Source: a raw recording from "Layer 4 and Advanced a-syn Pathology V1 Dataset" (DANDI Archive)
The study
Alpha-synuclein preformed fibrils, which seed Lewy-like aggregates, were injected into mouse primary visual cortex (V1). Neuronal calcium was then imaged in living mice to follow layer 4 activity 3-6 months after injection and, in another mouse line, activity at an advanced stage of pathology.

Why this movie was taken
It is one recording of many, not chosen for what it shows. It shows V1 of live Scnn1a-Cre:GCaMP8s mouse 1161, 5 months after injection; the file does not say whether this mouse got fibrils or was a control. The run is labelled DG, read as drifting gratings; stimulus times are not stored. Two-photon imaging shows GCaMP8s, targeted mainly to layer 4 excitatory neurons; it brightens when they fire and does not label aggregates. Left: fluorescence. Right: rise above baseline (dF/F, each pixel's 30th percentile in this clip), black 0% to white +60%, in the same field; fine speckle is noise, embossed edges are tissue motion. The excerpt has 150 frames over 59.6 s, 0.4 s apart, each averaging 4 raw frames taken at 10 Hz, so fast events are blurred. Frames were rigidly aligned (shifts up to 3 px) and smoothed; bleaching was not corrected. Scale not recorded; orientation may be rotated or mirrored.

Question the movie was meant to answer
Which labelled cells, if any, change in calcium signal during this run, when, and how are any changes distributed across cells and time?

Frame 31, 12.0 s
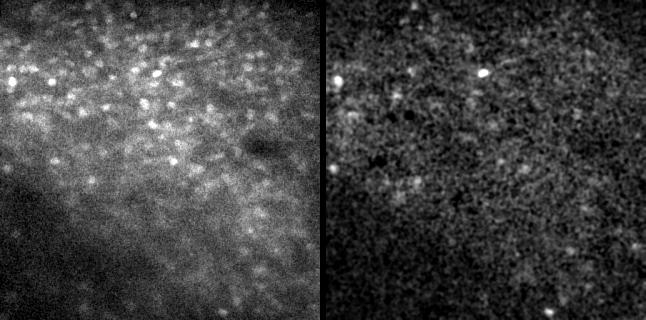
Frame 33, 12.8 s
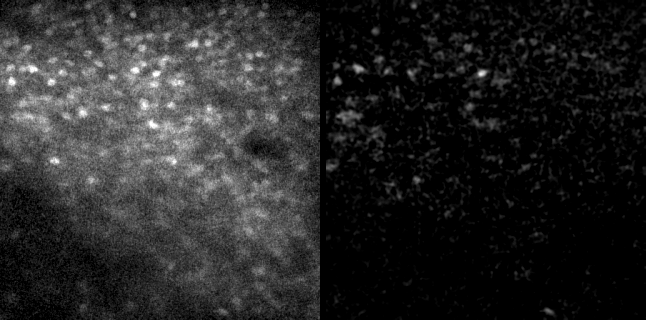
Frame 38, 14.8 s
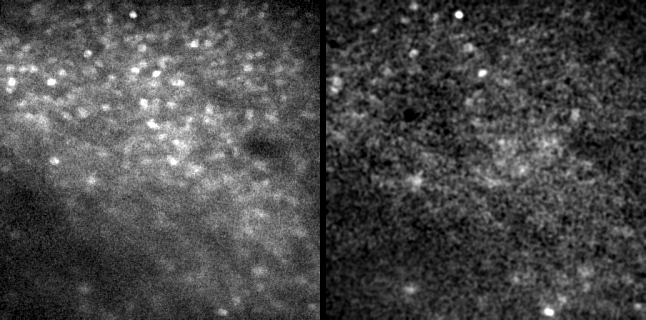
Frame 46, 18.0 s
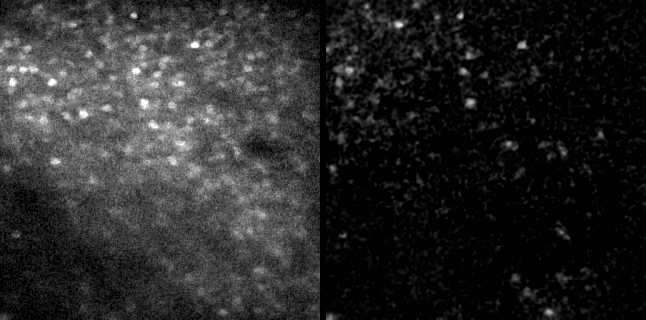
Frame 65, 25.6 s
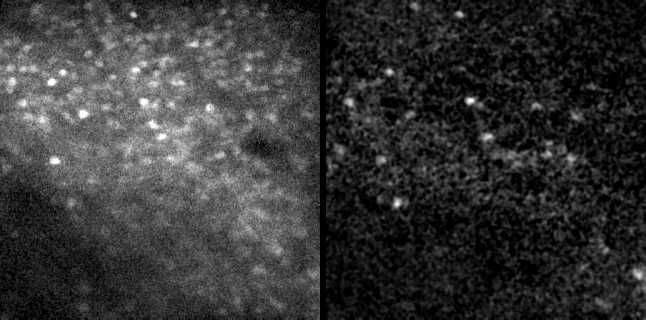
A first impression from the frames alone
Three cells that dip below baseline together are later active together. Seen: at 11.6-12.0 s three soma-sized dark spots stand out against raised surroundings. By position they match the bright isolated cell and two band somata that are raised in the same episode at 34.0-37.2 s; the isolated cell and one of the band cells are raised again at 42.4-43.6 s. One band cell is also dark at 0.0 s and the other at 14.8-15.2 s. Inference: these cells may fire through much of the clip, so their 30th-percentile baseline is high and the dark spots are real pauses. Shared modulation up and down would suggest common input, or common inhibition during the pause. A slow focus or bleaching trend affecting bright cells is the main rival.

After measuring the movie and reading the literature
Three dark cells are not firing together
Three bright brain cells do look dark together for about a second, but over one minute they share low and high moments no more often than chance, so nothing measured shows that they are linked.

The tests that would settle cause, repeated trials with stimulus times and a record of spikes, cannot be run here. What can be tested is whether these three cells share a time course, and in none of three pairs is that shown.

The three dark spots are real. At 11.6-12.0 s a bright isolated cell below the band (B) and two neighbours in the band (A, C) are the three dimmest of 235 measured cells relative to their surroundings. Movement and defocus do not explain them.

Their blackness exaggerates what the cells do. Each is 2-6% below its 30th-percentile baseline, while the tissue around it is 9-11% above its own. Each cell is raised for roughly half the minute or more, so that baseline sits above its floor, and a low cell in glowing surroundings looks like a hole. The first reader was right on this point, though C is merely at the low level it held for most of the first 29 s. Nor is the coincidence rare: 17 of 149 two-frame windows hold three or more bright dark cells, and independent traces always produced one.

The later joint activity mostly fails. A is on a plateau from about 17 to 38 s, C rises from 29 s, and B joins only around 35 s. All three are high together in 5 of 150 frames, where chance gives 3.8, and low together in 4, where chance gives 4.0. Of 646 spacing-matched triplets of bright cells, 77% are correlated at least as strongly.

Some results lean the other way. A and C are weakly positively related after field and trend removal (0.13-0.20). All three cells are brighter late than early, C by 49%. The joint test detects a strong real triplet but misses an added shared signal of 0.5 SD, and one of 1 SD in the highs. A weak link therefore remains possible.

The making of the movie contributed. The per-pixel 30th-percentile baseline creates the holes, clipping hides the peaks of A and B, 0.4 s averaging blurs fast events, and a 60 s excerpt holds few slow episodes. Unclipped pixels and four neuropil weights give the same answer.

All five other movies also show several cells dark at once; co-dark cells are elsewhere more correlated than random pairs in two and less in three, untested. No source paper was found. The nearest fibril study found correlations unchanged at rest and raised during whisking. Injection status is unknown, so pathology cannot be addressed. Nothing new is left.

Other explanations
1. Common input or inhibition (first reader): predicts positive correlation in all three pairs. After field and trend removal A-C is weakly positive (0.13-0.20), A-B is about zero and B-C is negative (-0.26). The decisive test, spikes or repeated trials with stimulus times, cannot be run. About 4%.
2. Slow focus drift or bleaching (first reader's main rival): predicts a common course. Late/early ratios A 1.07, B 1.12, C 1.49; 15 bright controls 0.69-1.09, so all three are in fact at or above most controls, which partly agrees with 'early low, later high'. But only C rises strongly, and correlations with sharpness are 0.18, -0.11, -0.14. <3%.
3. Tissue motion: shifts <=0.3 px at checked frames; axial motion was checked only through sharpness. <1%.
4. Neuropil weight or clipping hiding a link: weights 0, 0.5, 0.7 and 1.0 leave A-B and B-C between -0.10 and 0.00, A-C 0.12-0.23; unclipped pixels agree. About 3%.
5. B and C tuned to different grating phases or orientations: detrended r -0.39 (shift p<0.01) in clipped traces, -0.23 (p=0.04) in unclipped pixels, one-sided and uncorrected. Untestable without stimulus times.

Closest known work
Nearest opened: PMC8643497 (passages read). Same: fibril-seeded mice, two-photon traces, neuropil-corrected pairwise correlations against circular shifts. Differs: GCaMP6s in S1, striatal seeding, 9 months; correlations unchanged in stationary epochs, raised during whisking; baseline from a sliding 8th percentile.
PMC6971207 (passages read): Scnn1a layer 4 V1 calcium imaging. Same cell type and area; differs: familiarity lowers responses across days, F0 from gray screen.
PMC5519560 (abstract only): V1 layer 2/3 neuropil is strongly modulated and coherent over distance, which fits raised surroundings.
Left as new: nothing.

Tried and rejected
Gave no support for a three-cell link: raw, field-regressed, detrended and rank correlations; unclipped pixels; four neuropil weights; circular shifts; joint counts at several thresholds; brightness- and spacing-matched triplets; motion and sharpness; late/early change.
Lags up to 4 s: r between -0.33 and 0.35, no sharp peak, not tested for significance.
Noticed, no claim made: detrended B-C anticorrelation; weak positive A-C; 15 and 20 s peaks in the field mean, not attributable to gratings in 60 s without stimulus times; far more co-dark cells in rec_16239273.

